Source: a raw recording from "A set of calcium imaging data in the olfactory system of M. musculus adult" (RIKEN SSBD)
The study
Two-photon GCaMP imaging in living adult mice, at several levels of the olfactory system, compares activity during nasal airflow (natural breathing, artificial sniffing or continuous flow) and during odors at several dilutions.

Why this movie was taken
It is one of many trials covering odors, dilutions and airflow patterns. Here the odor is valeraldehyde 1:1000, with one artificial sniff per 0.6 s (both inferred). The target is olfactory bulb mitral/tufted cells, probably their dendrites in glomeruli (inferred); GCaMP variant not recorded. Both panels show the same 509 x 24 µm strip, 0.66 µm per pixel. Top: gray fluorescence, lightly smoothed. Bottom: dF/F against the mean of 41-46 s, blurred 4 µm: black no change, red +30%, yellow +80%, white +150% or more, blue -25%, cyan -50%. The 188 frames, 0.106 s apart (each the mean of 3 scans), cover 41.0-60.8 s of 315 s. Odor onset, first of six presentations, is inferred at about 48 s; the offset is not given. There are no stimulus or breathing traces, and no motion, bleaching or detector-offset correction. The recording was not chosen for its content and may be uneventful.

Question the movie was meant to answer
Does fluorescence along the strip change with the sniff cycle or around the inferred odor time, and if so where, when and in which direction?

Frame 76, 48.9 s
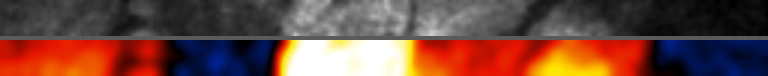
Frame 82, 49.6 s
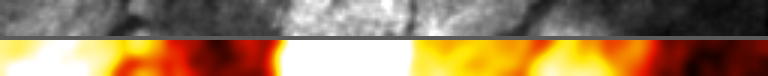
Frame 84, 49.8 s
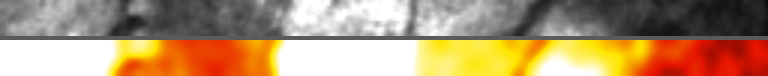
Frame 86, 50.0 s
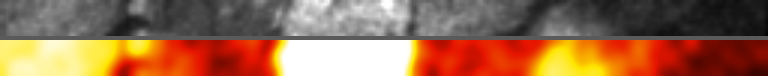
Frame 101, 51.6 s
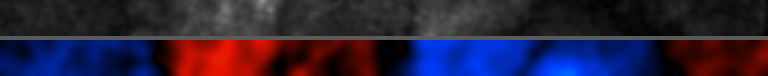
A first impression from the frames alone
Nearly a second of deep suppression with loss of the airflow rhythm, below every airflow trough. The kymograph shows one unbroken low stretch after the second odor burst, deepest near 51.2 s and about 36% below the mean, with no visible 0.6 s cycle. Ordinary troughs reach about 20%. The second glomerulus still cycles, so sniffs continue. Airflow troughs are therefore not the silent level of these tufts, and substantial tonic calcium must persist between sniffs. The abrupt loss of modulation suggests that the input itself is silenced, perhaps presynaptically or by adaptation; the mechanism is a guess.

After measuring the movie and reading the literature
After an odor, one glomerulus misses two sniffs
After one brief odor, the brightest cluster of odor-relay dendrites in a mouse olfactory bulb went dimmer than between ordinary sniffs and showed no measurable response to about two air puffs that some neighbouring clusters still followed.

What this rests on first: one presentation with sniffs. Five further presentations, single scans and receptor terminals were unavailable, so the rhythm loss is seen once and its cause is untested.

Each artificial sniff brightens several glomeruli every 0.600 s. Two odor peaks then drive most far higher. Afterwards the bright glomerulus goes quiet: its rhythm is 2.9% in frames 92-99, against a median of 27% elsewhere, and none of 131 overlapping windows outside the odor epoch is as low; the colour panel agrees. Its light sits at -55 to -59% (gray scale; -36% on the offset-laden colour scale), below every pre-odor frame. Of five clearly rhythmic regions, two lose the rhythm, one is reduced and two keep it, so the sniffs went on. The bright one misses two cycles, then recovers stepwise with peaks of -31, -6, +11 and +23%.

Two amendments: full silence is about frames 91-99, with recovery from 100, and the neighbour to the right stays flat for about three cycles. Continuous airflow gives a similar low (-57%), one of one movies, but cannot test the rhythm.

Averaging three scans and blurring cannot explain a loss that spares other regions in the same frames. Movement is unlikely because the loss stops at glomerular borders, although two patches registered worse after odor and texture correlation fell to 0.91.

An indicator model sets the limit of the claim. A calcium rhythm of unchanged size should still give at least 4.3%; one that shrank in proportion to mean calcium could give 2.1%, and would be missed. A strong fall in air-driven calcium is supported; complete abolition is not.

The first reader inferred tonic calcium between sniffs. Troughs are above the floor, but slow signal decay predicts the neighbour's troughs (-25.5 against -26.2%). In the bright glomerulus decay predicts deeper troughs than seen (-41 against -28%), which favours the reader there. Steady light under continuous flow, 1.6 to 2.3 times the floor, supports a standing drive in that condition.

Reduced sensory input is plausible, since suppressed M/T calcium usually accompanies reduced glutamate and mechanical responses of receptor neurons use cAMP. Against it, input glomeruli were rarely suppressed elsewhere and nerve block left bulb rhythm intact. Inhibition and after-hyperpolarization stay open. Response size is not the rule: a glomerulus at +169% kept its rhythm.

The nearest opened paper, PMC8474650, reports post-odor suppression in M/T glomeruli. What is left as new is selective loss of the air-driven rhythm; the probable source paper could not be opened. Imaging receptor terminals across all six presentations would decide between input and bulb.

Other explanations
1. Ordinary fall of calcium to near the indicator's floor, with the rhythm shrinking in proportion and becoming unmeasurable: not excluded, 0.25. It agrees on reduced activity but removes any special loss of rhythm.
2. Masking by decay of the odor response: rejected for G4, flat at the floor in frames 93-99; possible for G3.
3. Sniffs paused: rejected by G2 and G6 (0.02).
4. Focus shift or movement: 0.05. Against it: loss stops at glomerular borders and repeats as a low in the other movie. For it: lower texture correlation and worse registration in two patches, though those patches also changed brightness.
5. Bleaching: rejected, recovery follows within about 2 s. Clipping: rejected, G4 stays well above zero.
6. Averaging, blur or scaling: cannot make a selective loss; scaling changes the percentages.
7. Lateral inhibition from strongly driven neighbours: open. Odor response size alone is not the rule: G6 peaked at +169% and kept its rhythm, G4 at +170% lost it.

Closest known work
Nearest: PMC8474650 (opened, a check, passages): of 500 M/T glomerular measurements most return to baseline after odor, 62 are complex, including off-activity followed by suppression (2/500); input almost never suppressed. Same: post-odor suppression in M/T output. Differs: airflow rhythm not examined in the passages read. Left as new: the selective disappearance of the air-driven rhythm in 2 of 5 rhythmic regions, once.
PMC8059884 (opened): suppressive M/T calcium mostly with below-baseline glutamate; suppression during odor.
PMC7198493 (opened): mechanical response of receptor neurons needs cAMP; OMP knock-outs fall silent; slices.
PMC13116878 (opened): basal glomerular activity depends on nasal airflow.
PMC3027679 (opened): continuous flow abolishes the respiratory pattern and mitral cells fire continuously.
PMC3166066 (opened): nerve block leaves bulb baseline firing and respiratory locking unchanged; counts against an input-only account.
PMC7335155, PMC8127944, PMC8275716 (opened): no match in the passages read. PMC4585128 (abstract only): habituation after 30 s odor with reduced peripheral input.

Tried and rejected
Rejected for G4: sniff pause, repeated frames, bleaching, clipping, decay masking, averaging as sole cause. My first argument that a proportional change would leave about 11% amplitude is withdrawn: it ignored background light, and proportional shrinkage is allowed at 2.1-3.8% with a high floor. 'Only the bright glomerulus' is rejected: G5 is silent longer. 'Larger odor response gives rhythm loss' fails on G6. Between-sniff tonic activity: pure decay fits G5, not fully G4. No paper on post-odor loss of the airflow rhythm was found before the search limit. Not testable: five other presentations, single scans, input terminals, drugs.

